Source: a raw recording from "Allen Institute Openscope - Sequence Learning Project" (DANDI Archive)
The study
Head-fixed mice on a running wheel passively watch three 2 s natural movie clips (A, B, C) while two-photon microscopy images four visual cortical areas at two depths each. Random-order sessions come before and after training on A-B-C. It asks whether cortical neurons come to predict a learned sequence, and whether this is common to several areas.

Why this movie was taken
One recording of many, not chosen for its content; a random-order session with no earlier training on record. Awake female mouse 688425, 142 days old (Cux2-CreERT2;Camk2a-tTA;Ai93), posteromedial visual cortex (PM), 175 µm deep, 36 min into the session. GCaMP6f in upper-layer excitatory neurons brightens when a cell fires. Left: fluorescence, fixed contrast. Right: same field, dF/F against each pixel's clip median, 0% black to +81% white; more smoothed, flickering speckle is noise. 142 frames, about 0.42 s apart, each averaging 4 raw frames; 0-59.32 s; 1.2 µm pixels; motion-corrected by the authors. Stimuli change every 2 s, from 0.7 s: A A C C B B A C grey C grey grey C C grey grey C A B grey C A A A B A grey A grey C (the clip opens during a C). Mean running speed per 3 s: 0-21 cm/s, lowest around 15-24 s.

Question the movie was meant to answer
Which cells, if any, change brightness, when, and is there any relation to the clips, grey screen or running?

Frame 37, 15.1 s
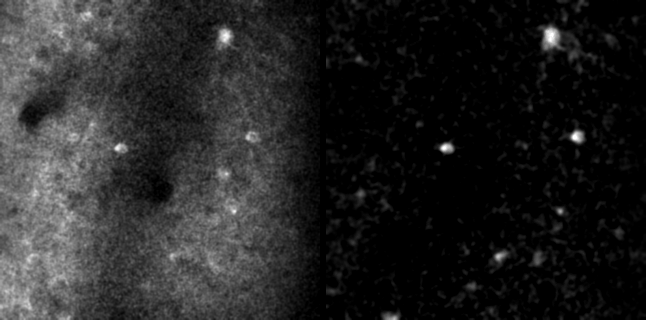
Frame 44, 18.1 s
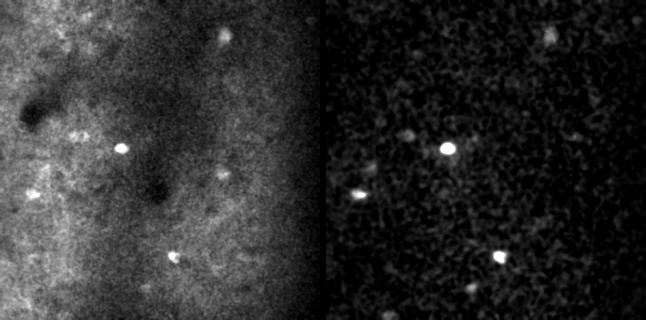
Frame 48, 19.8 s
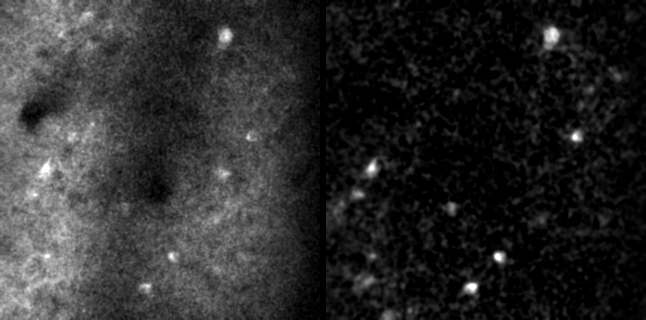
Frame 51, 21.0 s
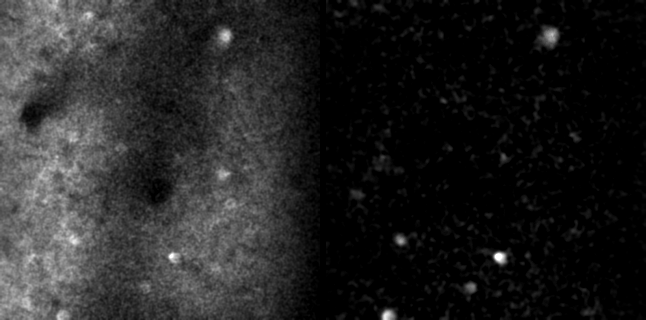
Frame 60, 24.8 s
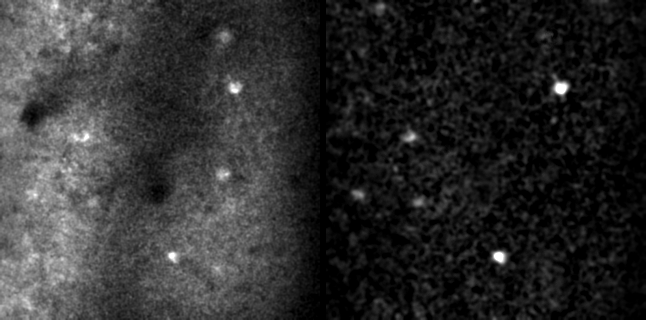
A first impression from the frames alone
The set of neurons answering clip C appears to change while the mouse is nearly still. Seen: the soma above the upper patch flares at most C endings (6.7, 8.4, 26.9, 34.9, 42.9 s) but is dark at 16.8 and 21.0 s, after the two Cs in the slow-running stretch. The spot beside the upper patch, lit in Cs at 25.2, 33.7, 42.1 and 59.3 s and faintly at 5.0 s, is dark at 15.1 and 19.8 s. The late-C soma misses two of eight full Cs, apparently the same two. The far-side early-C cell does the reverse: it fires in both slow Cs but is absent from the first two Cs. Inference: locomotion or arousal may select which cells encode the same clip, more than scaling all of them together. Slow drift in excitability would look the same with one slow episode.

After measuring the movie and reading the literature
When the mouse nearly stops, different neurons answer
While a mouse stopped running for about ten seconds, five of the six brain cells that usually answered one film clip went nearly silent and other cells were active; four days later only one of those five dropped out again during a single slow showing, so running alone is not shown to be the cause.

The cause is untested: pupil and gaze are not available, and this excerpt holds one slow episode. The same cells four days later mostly did not repeat the dropout.

Upper-layer neurons in PM answer a 2 s clip at set moments. The mouse saw clip C eight times in full here and had almost stopped during two. The first reader saw that different cells answered those two. The pixels confirm it: 5 of 6 cells locked to C in running trials fell to 4-35% of their usual size in both, while the ring-shaped cell rose to about 120%. One late-C soma, (75,240), kept 75%. Frames are stable, the silence does not depend on surround subtraction, and averaging or clipping could not silence these cells in the same two trials.

The change was reversible: running trials before and after resemble each other (0.32), slow and running trials do not (-0.02). The slow pair is the most disrupted of all 28 pairs, but as neighbours their fair rank is 1 of 7.

Is running the cause? Across clips, repeats look less alike the more speed differs, beyond elapsed time (-0.68; -0.63 four days later). Without the slow trials this nearly vanishes here (-0.16) and in AM (-0.10), though not four days later (-0.65). So in this movie it is the stop that matters, not graded speed. Many slow-period cells also fire in grey, and grey activity follows speed too: part of the apparent swap is a state signal added on top of the clip.

Four days later, in the same plane (r = 0.90), the late-C soma again failed in the one slow C, at 3.4 cm/s, but the other four silenced cells answered, and C-locked cells as a group responded normally (0.78). Across 21 cells speed preference correlates between days (rho 0.57), yet only 12 of 21 keep its sign. The ring prefers lower speeds on both days (-0.76, -0.77), with p = 0.10 on the second and firing outside C. Full rest versus slow walking might reconcile the days; so might gaze, pupil or a slow change in excitability.

I accept the observation, and the interpretation in part: some state-linked change is likely, selection of a C ensemble by running is not established.

The nearest paper I opened, PMC9481246, shows that behaviour lowers similarity between movie repeats and fits independent mixing better than gain; PMC8967903 found both signs of running tuning in PM. What is left is a cell-by-cell case. The dataset record reports nothing on it, and no source paper was found.

Next: split every C trial in both sessions by running, pupil and gaze.

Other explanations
1. Additive state cells plus a general loss of C gain at rest. For: many slow-period cells fire in grey; 5 of 6 C cells fall. Against: (75,240) keeps 75%; the ring rises; slow and fast vectors stay unrelated after removing slow-grey cells. About 0.4; overlaps the best explanation.
2. Gaze or pupil shift during the stop. For: would silence and recruit cells together. Against: changes also in grey. Untestable here. About 0.25.
3. A slow excitability episode unrelated to running. For: one episode, neighbouring Cs (1 of 7); 4 of 5 silenced cells answer a slow C on day 146; here the speed relation rests on the slow trials. Against: fast Cs before and after match (0.32); on day 146 two slow A trials 22 s apart match (0.38) while a fast A two seconds before one of them does not (0.04). About 0.25.
4. Clip history: Cs at 18.8, 24.8, 32.8 and 40.8 s all follow grey, only 18.8 drops out. Rejected.
5. Movement, focus, surround subtraction, display scaling: rejected. Averaging four raw frames, 0.9 px smoothing and 8-bit clipping can blunt or clip peaks but cannot silence five cells in the same two trials while others stay bright. The excerpting matters more: 59 s of a longer session leaves one slow episode.
6. Chance dropout: some stationary V1 trials keep only 0.33 of locked cells, but from 3 cells. Not excluded by one episode.

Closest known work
Nearest: PMC9481246 (opened, passages and part of the Discussion), Sadeh and Clopath. Same: repeats of one natural movie look less alike as pupil and running differ, across mouse visual areas including higher ones; independent mixing, not gain, fits. Differs: Neuropixels, 30 s movies, average activity in 1 s bins. Left as new: only this case, cell by cell in PM with one partial repeat four days later.

PMC8967903 (opened, passages): in PM and other areas cells are positively, negatively or non-monotonically tuned to running, more so during stimuli. Same: opposite signs in PM. Differs: decoding used gratings; in the passages read I saw no same-clip ensemble comparison.

PMC8397750 (opened, passages): V1 cells answer movies in timed episodes whose gain varies across weeks; says it is unclear whether behaviour explains heterogeneous gain. Differs: V1, weeks.

PMC8397766 (opened, passages): V1 movie drift over weeks, not explained by eye movement or arousal.

PMC12796763, PMC11289260, PMC9020820 (abstracts only): locomotion effects on motion-speed coding, response dynamics, and thalamic movie responses.

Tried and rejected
- Movement, focus loss, duplicated frames: none. Surround subtraction: not the cause.
- Monotonic drift: fast Cs before and after resemble each other.
- Clip history: four Cs follow grey, one drops out.
- Removing 10 slow-grey cells: slow-slow falls from 0.57 to 0.24; slow-fast stays near zero.
- Dropout on day 146: fails in 4 of 5 cells.
- Graded speed effect in running trials only: absent here (-0.16) and in AM (-0.10), present on day 146 (-0.65).
- Cell (75,240), unaffected here, goes the other way on day 146 (rho -1.0, p = 0.003 of seven cells tried, peaks only about 20%).
- AM grey: no relation (0.16). V1 clips: 0.15; V1 grey -0.27, p = 0.025, running only in the first 9 s.
- Day 146, leave-out by trial: cells locked to C in running trials respond as often in the slow C (0.78) as in the others (0.67-1.0).
- Stationary PM movies: too few locked cells (0-3).

